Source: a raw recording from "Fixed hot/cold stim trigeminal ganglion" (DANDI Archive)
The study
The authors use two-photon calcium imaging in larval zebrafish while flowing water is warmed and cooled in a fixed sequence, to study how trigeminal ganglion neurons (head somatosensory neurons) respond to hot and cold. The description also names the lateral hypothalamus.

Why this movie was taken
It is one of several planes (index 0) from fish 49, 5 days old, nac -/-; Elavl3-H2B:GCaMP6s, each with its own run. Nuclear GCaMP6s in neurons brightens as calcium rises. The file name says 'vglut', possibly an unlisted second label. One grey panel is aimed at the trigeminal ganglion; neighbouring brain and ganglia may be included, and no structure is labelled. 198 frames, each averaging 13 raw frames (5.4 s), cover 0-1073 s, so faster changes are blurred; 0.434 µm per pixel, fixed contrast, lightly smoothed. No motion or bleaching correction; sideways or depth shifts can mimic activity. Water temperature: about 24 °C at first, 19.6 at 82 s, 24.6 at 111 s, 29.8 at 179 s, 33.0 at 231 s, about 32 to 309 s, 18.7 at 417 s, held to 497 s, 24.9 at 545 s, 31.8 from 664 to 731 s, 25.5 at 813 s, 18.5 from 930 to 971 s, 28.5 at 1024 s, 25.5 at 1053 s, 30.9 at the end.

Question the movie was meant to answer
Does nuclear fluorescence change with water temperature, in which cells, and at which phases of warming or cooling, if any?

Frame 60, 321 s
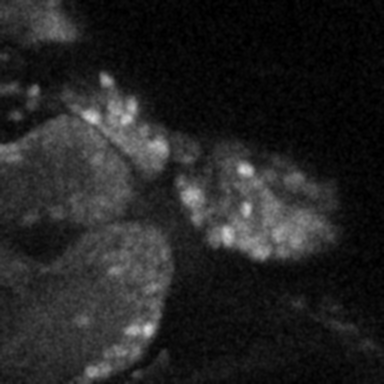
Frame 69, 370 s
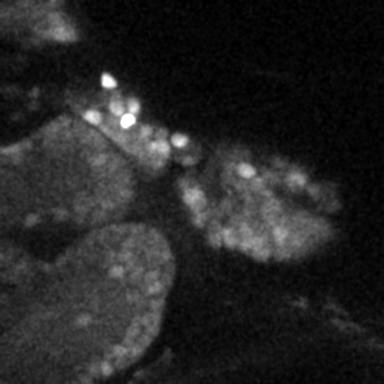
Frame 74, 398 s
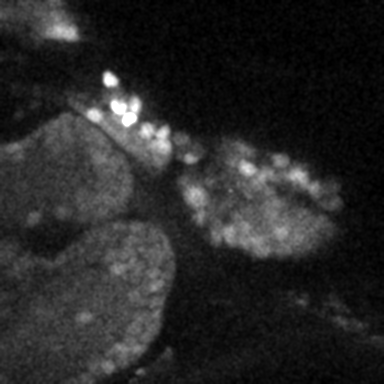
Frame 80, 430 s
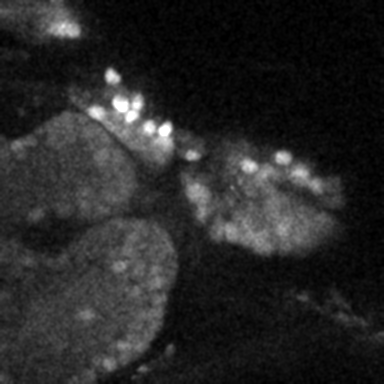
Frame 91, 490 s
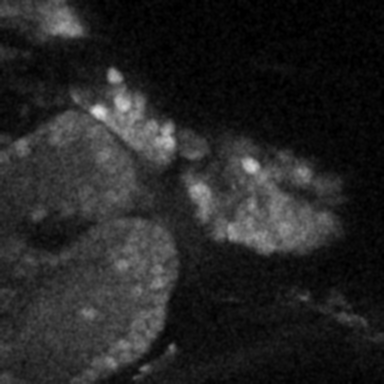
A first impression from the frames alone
Cells recruited by cooling out of heat but not by cooling from neutral: possible 'heat-off' or relief neurons. Seen: both cells stay near baseline when the water falls from 24 to 19.6 °C (60-87 s). After the first warm hold they creep up from about 255 s, when the water has only slipped from 33 to 32 °C, and reach saturation by 365 s while it is still about 25-26 °C. They rise again from 746-790 s, near 28-31 °C, then fade by 833-855 s when cooling almost stops. They stay quiet through most of the next steep fall from about 25 °C, until 932-942 s. A plain cold sensor should answer the coldest water; these cells seem to need recent warmth. Inference: they may report the end of heat, separately from the cold signal of the round neighbour, which does answer the 24 to 19.6 °C step. Cooling rate and duration differ between phases, so gating by warmth is not proven.

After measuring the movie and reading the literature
Three neurons that favour cooling from warm water
In one recording of one young zebrafish, three of eight nerve cells measured at the edge of the brain brightened more when warm water (32 °C) began to cool than when neutral water (24 °C) did, but two of them also fired strongly in cold water, and other recordings could not confirm the pattern.

Said first: the decisive test, repeated equal cooling from several starting temperatures, cannot be run here. This movie has one warm-start fall (R3) to set against two neutral-start falls at similar rates (R1, R4), and recurrence in other movies is not established. Models trained on the first 600 s fail on the rest.

What is seen is narrower than the first reading. Of eight measured cells in the brain-edge cluster, three favour the warm start. At 4.4 °C of cooling, the outermost cell changes by +0.13, +1.09 and -0.05 in R1, R3 and R4; a neighbour ('upper') by +0.13, +0.62 and +0.03; the deeper cell by +0.55, +1.13 and -0.01. Over 12 combinations of background subtraction and depth, outer and upper pass every time, deeper nine times, and the other five cells never. The rise starts near 31 °C in the slowest part of the fall, and the neutral falls come before and after it, so neither faster cooling nor a steady order effect explains the difference.

Evidence against a strict need for recent warmth is substantial. The deeper cell doubles in the first cooling, and at 3 °C depth its first response matches the warm one. At 931-948 s, in 18.5 °C water, outer and deeper burst to saturation; including that burst, outer's cold peak exceeds its warm-start peak. Brief warmth followed by cooling evokes nothing, and creeping during constant warmth occurs in the first hold but hardly in the second. The round 'cold' neighbour creeps too.

The simplest account is a group of adapting cooling-sensitive neurons with different working ranges: these three near 31-32 °C, r1 and r2 at 26-28 °C in the large fall. Heat-off signalling and bursts linked to arousal or movement remain possible. Cause, mechanism and even the ganglion are untested.

Could the recording produce it? There is no projection or excerpting, and 5.4 s averaging cannot make rises lasting over a minute. Focus is a lesser risk in this plane: nuclei stay visible and residual movement is under one pixel. In the other planes the same criterion is met by fibres and edges, so none of the five counts as a repeat; one cell in plane 4 of the same fish is only suggestive.

The record holds no results, and no paper was found. The nearest opened work, PMC4591370, already describes transient, adapting responses of mammalian cold terminals to cooling from warm skin temperature; PMC5492152 describes varied thresholds. What is left as new is at most three zebrafish cells in one run.

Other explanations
1) Heat-off or relief cells with memory of sustained warmth (17%). For: 'rate x recent warmth' has the best full-record R2 (0.78 outer, 0.81 upper, 0.82 deeper), with small or no BIC advantage; brief warmth is ineffective. Against: trained on 0-600 s its held-out R2 is 0.18, -6.0 and -1.2, and no model predicts well; it does not predict the cold burst.
2) Spontaneous, arousal or movement-linked bursts on a weak thermal response (18%). For: the 931 s burst lasts about 3 frames and is strong in two cells together; only one R3. Against: two graded rises of 80-150 s aligned with the two falls from long warm holds.
3) Focus or depth change (8%). For: tissue moves about 11 px with temperature (r -0.64), and the criterion is fooled in the other planes. Against: local residual under 1 px, bodies visible, backgrounds change 3-10%.
4) Absolute cold sensor: R2 0.18, 0.06, 0.04; rejected alone, though the 18.5 °C burst could be an added cold response.
5) Cooling rate alone: R2 0.70-0.78, but it does not give R3 above R1 and R4 in outer and upper.
6) Desensitisation by the preceding ramp could lower R4 but not R1.

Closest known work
Nearest opened: PMC4591370. Mammalian corneal cold terminals fire at warm resting skin temperature, give a transient response to cooling, are silenced by warming and adapt, attributed to TRPM8 desensitisation. Same: transient, adapting cooling response beginning in the warm range. Differs: mouse and a model; no comparison of similar falls from neutral and warm.
PMC5492152 (opened, passages): mouse cold fibres with varied thresholds, including a dynamic type starting near 30 °C with little static response, described in TRPM8 knockouts. Differs: skin nerve, no warm-history test.
PMC4843090 (opened, passages): insect cold, warm and cold-warm neurons; general parallel only.
PMC6618937 (ambient temperature shifts TRPM8 threshold): not in the open collection; lead only.
Recalled, unchecked: mouse spinal cooling coding relative to baseline; zebrafish trigeminal heat ON/OFF cells.
Left as new: at most, three zebrafish cells in one run that favour a warm start at similar cooling rate.

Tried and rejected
- Automated searches in all movies: the criterion is met by fibres and edges in planes with depth shifts, so counts there are not evidence of recurrence.
- Encoding models: no model predicts held-out data well, so no mechanism is claimed.
- Bleed-through from the round neighbour as sole cause of deeper's R1 response: different peak times (frame 14 against 16).
- Whole-field flash at 931 s: only a few cells jump.
- Background choice or comparison depth as cause: outer and upper pass 12 of 12 settings, deeper only 9 of 12.
- Averaging, excerpting or display: single plane, no projection, whole run shown. 5.4 s averaging blurs bursts but cannot create rises of 80-150 s; clipping shrinks large responses; smoothing can mix touching cells, a concern for deeper, upper and round but not for the isolated outer cell (inference).

